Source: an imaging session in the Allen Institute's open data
# A motor cortex neuron earns water with activity it already had

For 26 minutes, one neuron in a mouse's motor cortex pulled a water spout towards the animal's mouth. It shared its bursts with many of its neighbours, and it had been active with the same partners while the mouse rested before the task. When performance improved, the bursts did not become more frequent. For a few minutes, the neuron's activity moved to the start of the trial.

About a quarter of the recorded cells brightened sharply when the spout pulled away, but only if it had come within about a millimetre of its goal. Most of those cells dimmed during rewarded licking. Water itself added little. Much of what looks like a signal of success here is better explained by nearness and movement, including movement of the brain itself.

## The circuit and the task

Layer 2/3 of motor cortex combines input from sensory cortex, thalamus and other frontal areas, and feeds the deeper layers that command movement. A brain-computer interface lets an experimenter decide which of its cells matters. Daie and colleagues (2026, bioRxiv preprint) found that mice in this kind of task raise the chosen neuron's activity within tens of trials, while most surrounding cells change little.

Here the subject was a head-fixed, water-restricted female, five and a half months old. A two-photon microscope followed 39 hand-picked cells, 150 µm deep in primary motor cortex, 58 times a second. Their fluorescence is a blurred report of firing. The records do not say how the calcium indicator was introduced, so the cells cannot be called excitatory or inhibitory. Nor do they say how much training the mouse had had.

A sound started each trial. The spout then advanced at a speed set by how far one cell's brightness exceeded a threshold. That cell is called the control neuron below. If the spout covered 7 mm within 10 seconds, a lick released water. The spout withdrew three seconds after a failure. After a reward it waited three seconds and then until the control neuron had been quiet for 0.2 seconds. The next sound followed about 0.7 seconds after withdrawal began. The mouse earned water on 113 of 144 trials.

Responses are given as percentage changes in brightness. A cell's "floor" is its slowly varying brightness between bursts. All measurements come from this one session, and the mechanisms offered are interpretations.

## A departing spout registers only from close by

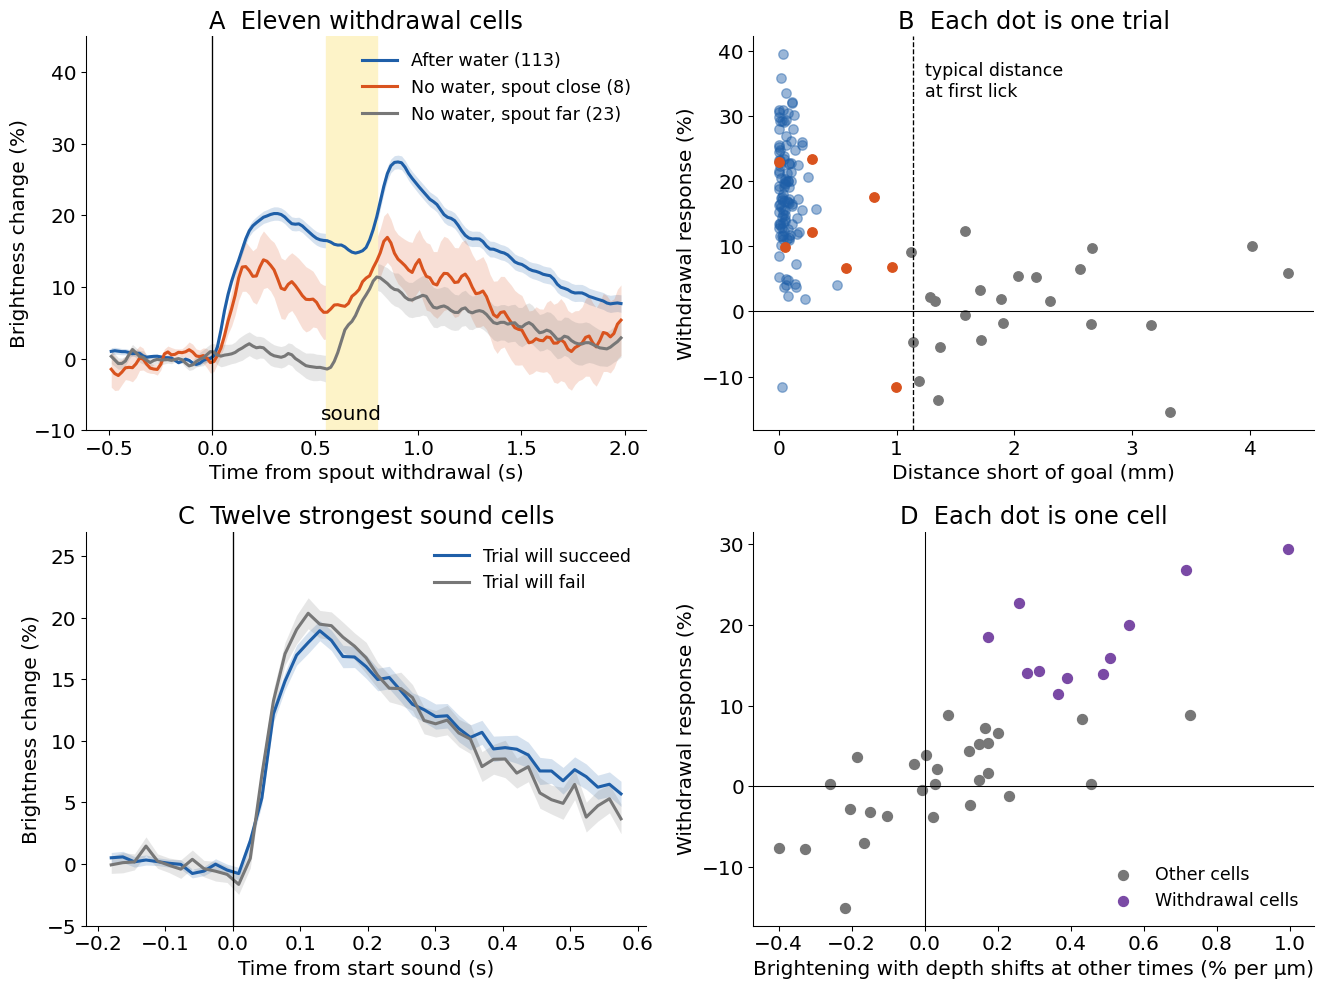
Trials after a reward began with two volleys of brightening, one as the spout withdrew and one at the sound (panel A). At withdrawal, 24 of the 39 cells brightened and 9 dimmed, more than at randomly shifted times. Eleven cells brightened by over 10%. These withdrawal cells reached half their peak in about 0.1 seconds and peaked at 0.3 seconds.

After most failed trials the first volley was missing. That looks like a memory of reward, but a failed trial also leaves the spout stranded somewhere along its track, and the stranded spouts separate the two explanations (panel B). The withdrawal cells rose by 18% after water. They rose by 11% after the eight failures that left the spout within 1 mm of the goal, although no water had come. After the 23 that left it farther away, they rose by only 1%.

The 1 mm boundary was chosen after seeing the data, but the difference survives allowance for that choice (p = 0.002). On successful trials the tongue first touched the spout at a similar distance, a median of 1.1 mm. Licking did not decide the response, however. Two close failures without recorded licks gave 7% and 12%, while five farther ones with licks averaged 2%. The motor ran on far trials too, so its noise is a poor explanation.

The response therefore needs a nearby spout but not water. My guess is that the spout touches whiskers or the skin around the mouth, and that its departure reaches motor cortex as touch or provokes a quick facial movement. A substantial part of the signal may be mechanical. The cells that responded most were those that brightened with shifts in focal depth at other times (r = 0.81, panel D). Two cells dimmed by 10% and 14% within about a tenth of a second, which is suspiciously fast for fading calcium.

## The start sound reaches nearly every cell, whatever follows

The second volley was broader and faster. The sound brightened 35 of the 39 cells and dimmed none. The median response was 6% and the largest 37%. The twelve strongest responders, seven of them withdrawal cells, reached half their peak in about 60 ms and peaked at about 130 ms (panel C above). The sound's timing varied a little between trials, and the volley shifted with it one for one, so it is not a response to the spout leaving or stopping.

This group responded on 97% of trials and did not habituate, averaging 15% in the first quarter of the session and 18% in the last. Its response was about the same after success and failure (16% and 18%). Its size said nothing about how long the coming trial would take (rank correlation 0.01). The control neuron's own immediate response was only 3%.

A signal so fast, widespread and indifferent to outcome resembles an alerting input, or the twitch that a sudden sound can evoke. The weaker responses may belong to the axons and dendrites around each cell, whose light is mixed in with its own.

## Licking divides the cells, and water adds little

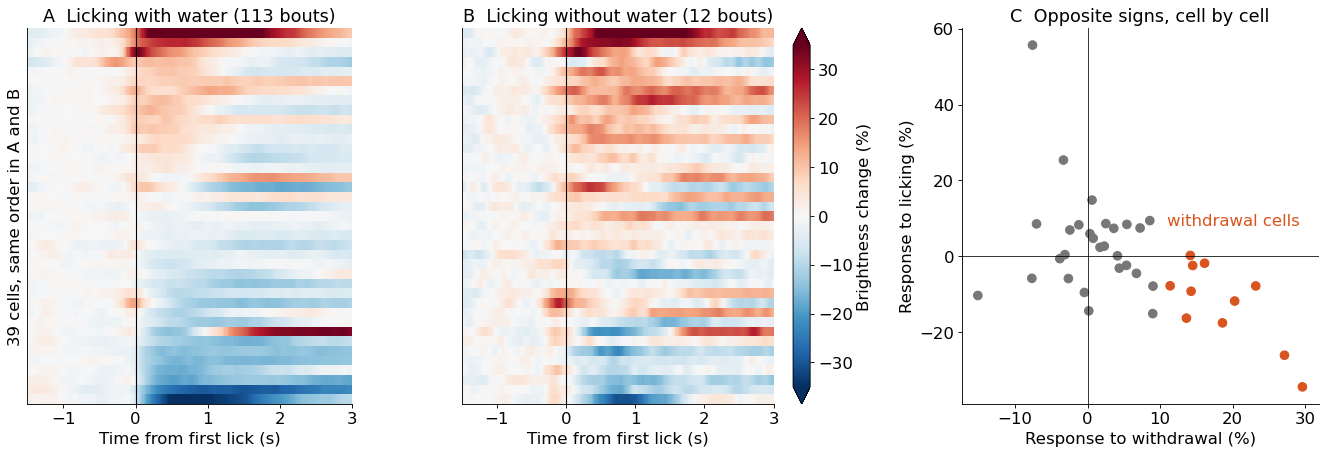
The mouse anticipated its reward. On 110 of 113 successes it was licking before the spout arrived, typically starting 0.6 seconds before the water. In the first second of licking, 15 cells brightened and 17 dimmed, with extremes of +56% and −34% (panel A). With 32 of 39 cells involved, this is far from a sparse response, though hand-picked cells are likely to be unusually active.

Twelve bouts of at least four licks brought no water. They produced much the same pattern across cells, with a correlation of 0.90 (panel B). One cell looked like a reward detector, rising by 30% about two seconds into a rewarded bout. It also rose after dry bouts, by 20% on average, though on only about half of them. Once the timing of licks and trial starts was known, the timing of water explained a further 0.2% of the median cell's variance in held-out data, and about 2% at most, though dry bouts were too few to reveal much. Conversely, licking added 4.5% to what water and trial starts explained.

Cells that favoured withdrawal tended to oppose licking (correlation −0.57, panel C). Eight of the eleven withdrawal cells dimmed significantly during rewarded licking. Here water may matter: the group fell by 12% in rewarded bouts and only 2% in dry ones. Some of that gap reflects the fading of the opening volleys on quick trials, since the fall was 8% on slow ones.

Licking could suppress these cells through local inhibition, or by removing an input that depends on posture. But licking and withdrawal also move the tissue in opposite directions, as described below, so the opposition need not reflect two states of the circuit.

## The control neuron bursts with its existing partners

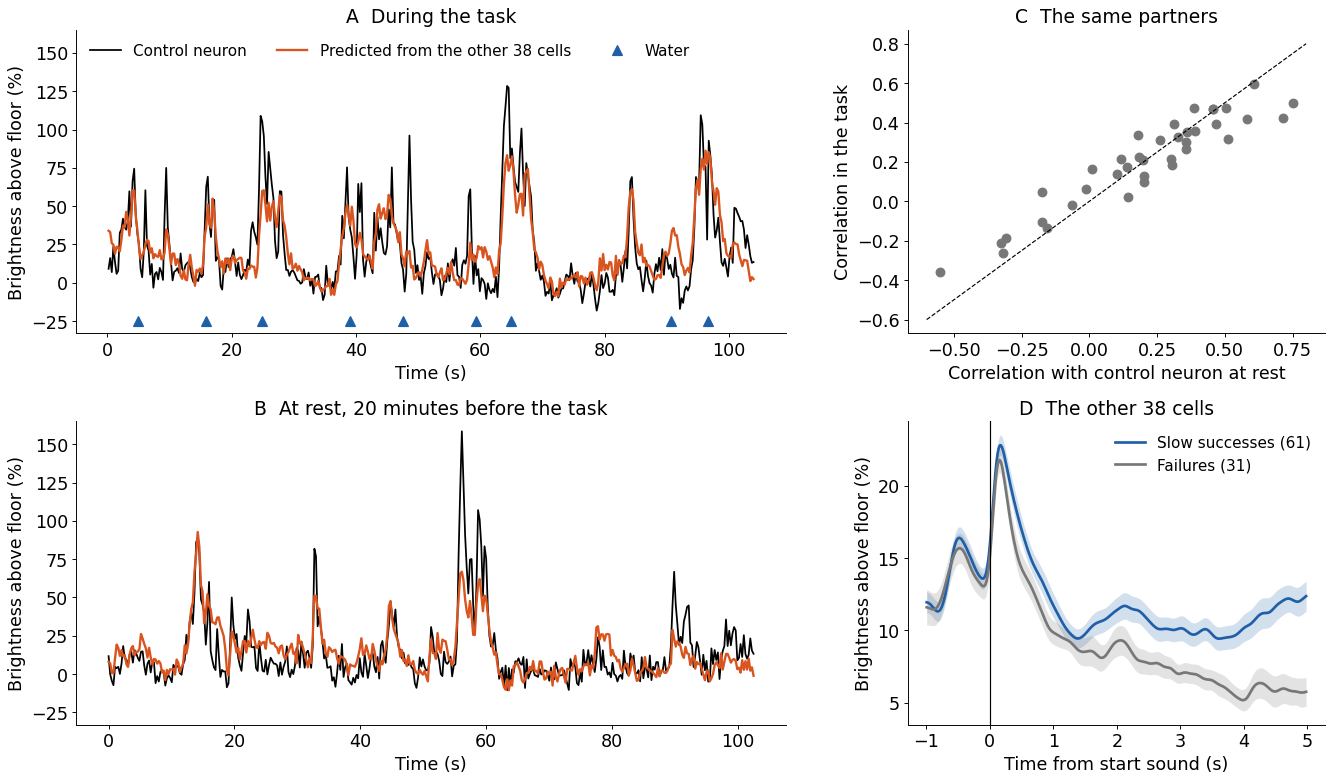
The control neuron produced 178 bursts, counted as rises of more than 40% above its floor. The median burst peaked at 62% and lasted 0.9 seconds, long enough to suggest a run of spikes. Bursts filled 13% of the session, and their spacing was about as irregular as that of random events. As expected of events that move the spout, they appeared in 93 of 113 successes and only 3 of 31 failures.

They were not private events. During bursts, 26 of the other 38 cells brightened and 4 dimmed. Together those cells predicted 51% of the control neuron's variance in held-out stretches of the session (panel A). This made it an ordinary member of the network, since the median cell was 49% predictable. The average brightness of the other cells predicted only 19%, so a uniform background glow is not the explanation. Task events, licking and measured brain motion together predicted 24%.

The partnership was already in place during 104 seconds of rest, recorded 20 minutes before the task. The relationship found in the task predicted the neuron's resting activity with a correlation of 0.78, against at most 0.36 when the two were shifted in time (panel B). Its correlations with individual cells were nearly the same in both conditions (r = 0.94, panel C). The rest period held only a handful of bursts, which makes this a small sample.

One likely source is a shared input linked to movement or arousal. Movement-related activity is widespread in the mouse brain and especially strong in motor regions (Wang and colleagues, 2025, Nature Neuroscience). Here 136 of the 178 bursts began within 1.5 seconds of a lick, against 45% of all moments, partly because bursts bring the spout into range. The 16 bursts well clear of both licks and trial starts recruited the neighbours more weakly, although in a related pattern (r = 0.55). The mouse may have been steering the neuron by moving its body.

## Bursts gather near the goal, and failures are shared lulls

In the 130 trials after the easy opening, the neuron began 5.8 bursts a minute while the spout was in the first 4 mm of its track, and 12.3 a minute once it was closer. Some increase is expected anyway, because an active neuron both advances the spout and tends to stay active. Replaying its activity from shifted starting times gave a 1.25-fold increase (95% range 0.8 to 1.8), short of the real 2.1-fold.

Part of the excess came once licking had begun. Without those moments the increase was 1.3- to 1.8-fold, depending on how a burst's start was marked, and only the larger figure exceeded chance. My guess is positive feedback through the animal: activity brings the spout closer, the mouse starts to lick at it, and that movement drives the neuron again.

Failed trials had a normal response to the sound and then faded (panel D above). Two to four seconds after the sound, the other cells sat 7% above their floors on failures. They sat 10% above on successes slow enough to be still under way (p = 0.002). Of the 38 cells, 34 were lower on failures. Part of this is built in, since a failure selects a quiet spell in a neuron whose activity they share, and shifted replays gave about 40% of the gap. Their lull gave no clear information beyond the control neuron's own. A lapse in arousal or fidgeting is a reasonable guess.

These lapses barely carried over. The mouse succeeded on 77% of trials after a success and 73% after a failure. The control neuron did start somewhat higher after a success (22% above floor against 14%), a borderline difference.

## For a while, the neuron's activity came earlier

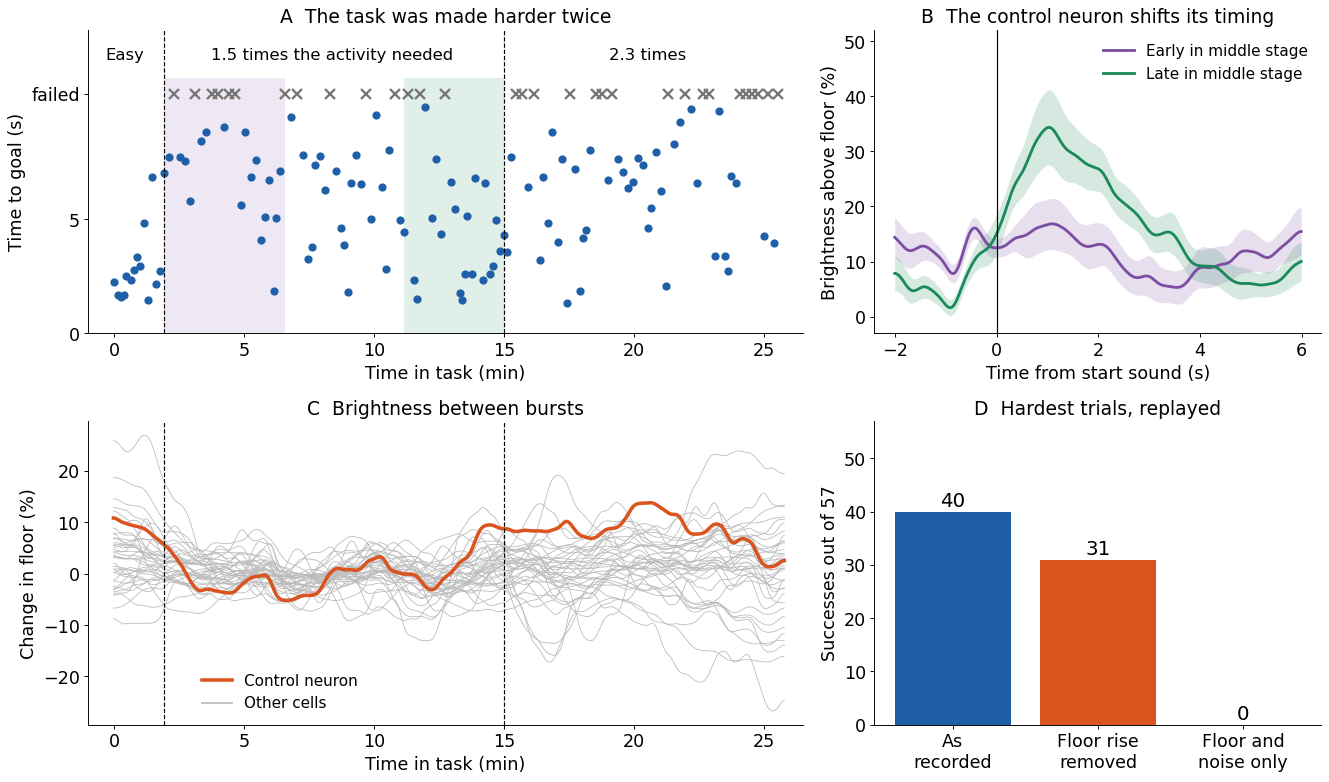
The mouse won all of its first 14 trials, in a median of 2.4 seconds. The experimenter then raised the amount of activity required to 1.5 times the original, and 13 minutes later to 2.3 times (panel A). The mouse won 59 of 73 trials in the middle stage and 40 of 57 in the last.

During the middle stage, with the rule fixed, median trial time fell from 7.7 seconds in the first 24 trials to 4.7 seconds in the last 24. Yet the control neuron burst no more often, at 6.7 and then 6.0 times a minute. Its average brightness above floor was 14% in both periods.

The main change was timing (panel B). In the two seconds after the sound, its activity nearly doubled, from 15% to 28% above floor (p = 0.01). This was the largest increase among the 39 cells, whose median change was under one percentage point. With the floor held constant, a replay of the real trials still sped up, from 8.1 to 5.3 seconds. Replays from arbitrary starting times did not (7.6 and 7.4 seconds).

Daie and colleagues also found change concentrated in the chosen neuron, and propose that learning reroutes preparatory activity towards it. But their neurons gained activity in the last second before reward, and hardly at all early in the trial. This mouse may simply have made a familiar movement sooner. The experimenter may have ended the stage because of a good run, which would flatter its final trials.

The advantage did not last. The early activity had already been 23% in the easy trials, and it slipped back to 21% in the last stage. By then real trials were no faster than replays from arbitrary times (7.4 against 6.8 seconds). Six of the last ten trials failed. Licks per reward fell from about 14 to 8.5 over the session, so thirst may have been waning.

## A small rise in the neuron's floor was worth nine rewards

The threshold lay close to the control neuron's floor, so the spout crept forward even between bursts. Bursts supplied only 32% of its travel, or 44% counting their rising and fading edges. Smaller fluctuations, the floor itself and measurement noise supplied the rest. The final second of a successful trial covered a median of 30% of the track, whereas Daie and colleagues found most of the movement there.

Success rates therefore say little about skill. Fed through the same rule, the neuron's resting activity would have won 82% of ten-second windows at the middle setting and 61% at the hardest. The mouse actually won 81% and 70%.

The arrangement also magnified slow changes. The neuron's floor was 8% higher in the last stage than in the middle one (panel C), while its burst rate stayed at 6.7 a minute. Removing that rise in a replay cut successes from 40 to 31. Floor and noise alone won none, so real fluctuations remained necessary (panel D).

The rise began before the task became harder, and it only restored the level of the opening minutes. It was the second largest among the cells, whose floors changed by anything from −13% to +13%. It could reflect more sustained firing. The image also drifted about 7 µm sideways during the session, and the interface would reward either cause alike.

## How much is movement of the brain?

Shifts in focal depth can masquerade as behaviour-related activity (Ryan and colleagues, 2020, Journal of Physiology), and this brain moved with the task. Licking displaced the image by about 2 µm sideways and, by a noisy estimate, about 9 µm in depth. Withdrawal brought a similar shift in the opposite direction, but only when the spout had been close.

Measured motion predicted 14% of the median cell's variance, and 38% in the worst case. Depending on how it was allowed for, about half to three quarters of the typical withdrawal response remained, and 40 to 90% of the licking response. Their opposition is the most exposed finding, ranging from nearly intact to absent. These figures are rough, because motion was sampled only once a second and activity may itself sway the depth estimate.

Two findings look safer. Responses to the sound were unrelated to the cells' sensitivity to depth (r = 0.12), and the control neuron's partners at rest and in the task still matched with motion allowed for (r = 0.86).

No pupil, face or limb recordings were available. Touch, arousal and body movement thus remain candidates for the input that drives these cells together.

